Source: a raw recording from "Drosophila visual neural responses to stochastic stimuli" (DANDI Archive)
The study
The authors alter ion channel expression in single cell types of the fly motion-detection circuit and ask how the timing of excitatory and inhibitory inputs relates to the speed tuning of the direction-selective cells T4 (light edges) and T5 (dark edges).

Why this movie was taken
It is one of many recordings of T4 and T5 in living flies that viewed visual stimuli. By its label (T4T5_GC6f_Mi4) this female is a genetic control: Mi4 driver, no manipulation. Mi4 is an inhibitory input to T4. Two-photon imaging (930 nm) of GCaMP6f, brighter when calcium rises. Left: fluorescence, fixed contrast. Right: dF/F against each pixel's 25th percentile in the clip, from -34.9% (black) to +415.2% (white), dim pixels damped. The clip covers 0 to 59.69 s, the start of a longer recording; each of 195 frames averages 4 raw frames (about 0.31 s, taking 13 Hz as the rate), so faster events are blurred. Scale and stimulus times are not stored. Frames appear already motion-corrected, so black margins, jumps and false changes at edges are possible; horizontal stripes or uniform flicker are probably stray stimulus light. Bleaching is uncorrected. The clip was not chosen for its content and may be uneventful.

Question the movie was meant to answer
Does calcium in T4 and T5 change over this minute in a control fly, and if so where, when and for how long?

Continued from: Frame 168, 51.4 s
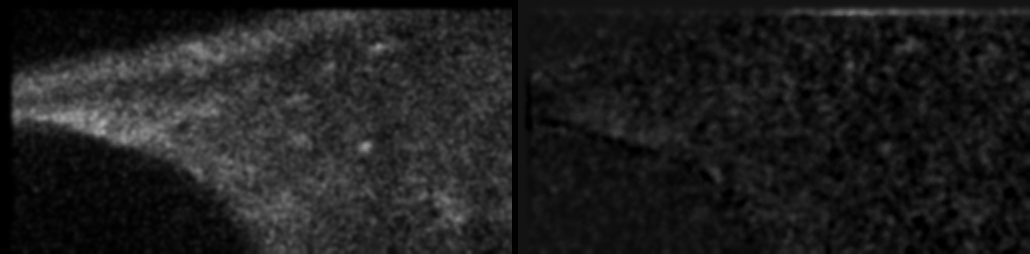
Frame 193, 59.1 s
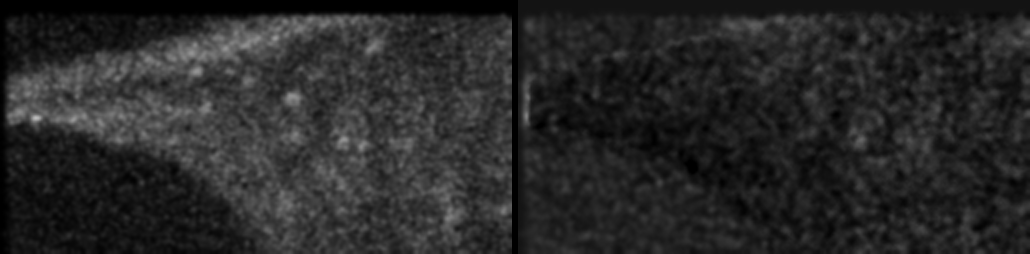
T4 and T5 stay close to rest for about seven seconds, with no layer or group of processes sustaining a calcium rise. The last excess in the lower band clears: the bright stretch near the tapered tip fades in raw fluorescence by 52.6 s, as its slight dF/F elevation disappears. A small far-side cluster, where the fourth response began, rises about 40% above rest from 53.8 to 54.5 s and is gone by 55.4 s. It could be a brief, weak calcium transient without a matching change in light, though a focal-plane change could contribute.

From about 57.2 s dF/F lifts over the dark area, so stray stimulus light is climbing again, gradually, and by 59.1 s it has covered nearly half of its usual range. With that light allowed for, the outer part of the upper band rises about 50% above rest at 58.8 and 59.1 s, and a patch in the middle of the neuropil about 30%, as the lower band stays flat. Weak rises of this kind also preceded the first response, so some T4 cells may be starting to respond. Several compact spots sharpen in raw fluorescence at 59.1 s; because the tissue shifts too, varicosities entering focus may add to this.

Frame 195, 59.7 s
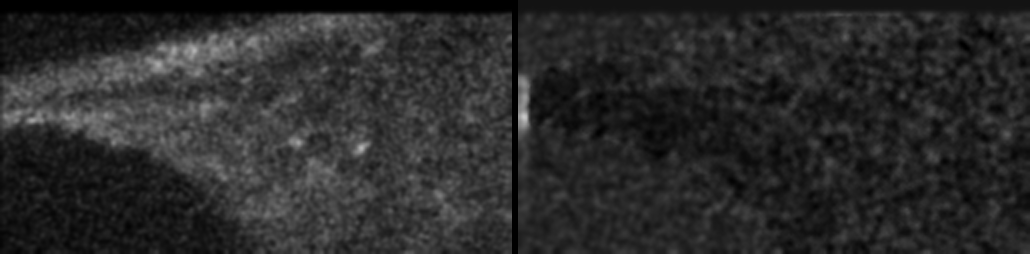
T4 and T5 end the clip close to rest, perhaps at the edge of another response. The weak rises in the outer upper band and the middle of the neuropil are almost gone by 59.4 s. At 59.7 s the upper band nearer the tip is about 25% above rest, the level it had at 10.2 s just before the first response, when the stray light stood at a similar level; one time point is too little to call it calcium. One compact spot of the pair stays bright in raw fluorescence while the prominent spot nearer the upper band disappears and a faint neighbour sharpens, probably indicator-rich varicosities moving through the focal plane. The rim at the tip is a motion edge effect.

The stray light is still climbing. Over the minute, this control fly's cells gave four strong, local, travelling responses, near 10–14, 24–26, 33–38 and 45–49 s, usually about 1 s at any one site, with weaker tails. The first and third came with rising light and used the upper band; the second and fourth came mainly with falling light and used the lower band. Bright edges driving T4 and dark edges driving T5 would explain that, but the stimulus is not recorded, and what Mi4 inhibition contributed cannot be told here.

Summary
T4 (light edges) and T5 (dark edges) compare excitation and inhibition from neighbouring points in space. From other work, motion in the preferred direction depolarises them and opens calcium channels, while the opposite direction is suppressed; Mi4 supplies one GABAergic input to T4 (PMC5435463). GCaMP6f reports the calcium.

In this control fly a weak general elevation faded within about 2 s and the cells rested until about 10 s, then gave four travelling responses. In the first (10–14 s, weak tail to 19 s), the upper band rose, then activity crossed the far neuropil away from that band. The second (23.7–26 s) swept along the lower band from the tapered tip outward while a far group crossed as before. The third (33–38 s) crossed the far neuropil the opposite way and ended in the upper band. The fourth (45–49 s) also ran the opposite way, with the lower band active toward the tip. Stray light climbed gradually at 8.5–13.5 and 33.5–38.8 s and fell at 21.5–26 and 46.5–51 s. Bright edges, then dark edges, swept one way and then the other would explain this, but no stimulus record confirms it.

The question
Largely answered. Calcium clearly rises, locally and transiently: in the far half of the neuropil in all four responses, in the upper band only in the first and third, and in the lower band only in the second and fourth. After removing stray light, the upper band reached about 90 to 100% above rest and stayed nearly flat in the dimming sweeps; the lower band did the reverse. Activity moves far more than the tissue. Individual sites stay raised for about 1 s (median 0.9 s; weaker tails of several seconds), and each sweep crosses the far neuropil in about 2.5–3 s. The cells are near rest in the steady light between sweeps. The movie cannot prove T4 or T5 identity or layers, show stimulus times or show what Mi4 contributes.

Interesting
1. The bands follow the sign of the light change, not the direction of travel. The upper band may therefore be T4 dendrites in medulla layer 10 and the lower band T5 dendrites in the first lobula layer, rather than lobula plate layers, which serve one direction each. Pattern: sure; identity: fairly sure. Test with separate T4 and T5 driver lines and stimulus logs.

2. In the far neuropil the strip used depends on direction instead. The first two sweeps lit one strip; the two reversed sweeps lit a neighbouring strip farther from the tip, each for rising and falling light alike. This is what two lobula plate layers of opposite preferred direction, shared by T4 and T5 terminals, should show. Pattern: fairly sure, from one pass each; cause: moderately sure. Test with repeated opposed edges.

3. Processes at the first response's core stayed weakly raised from about 15 to 19 s, and the lower band for seconds after the second and fourth responses, longer than GCaMP6f takes to release calcium (PMC5138832). Weak continuing input or slow calcium clearance could cause this. Moderately sure of the tails, unsure why. Test with voltage imaging alongside calcium, and by repeating the stimulus.

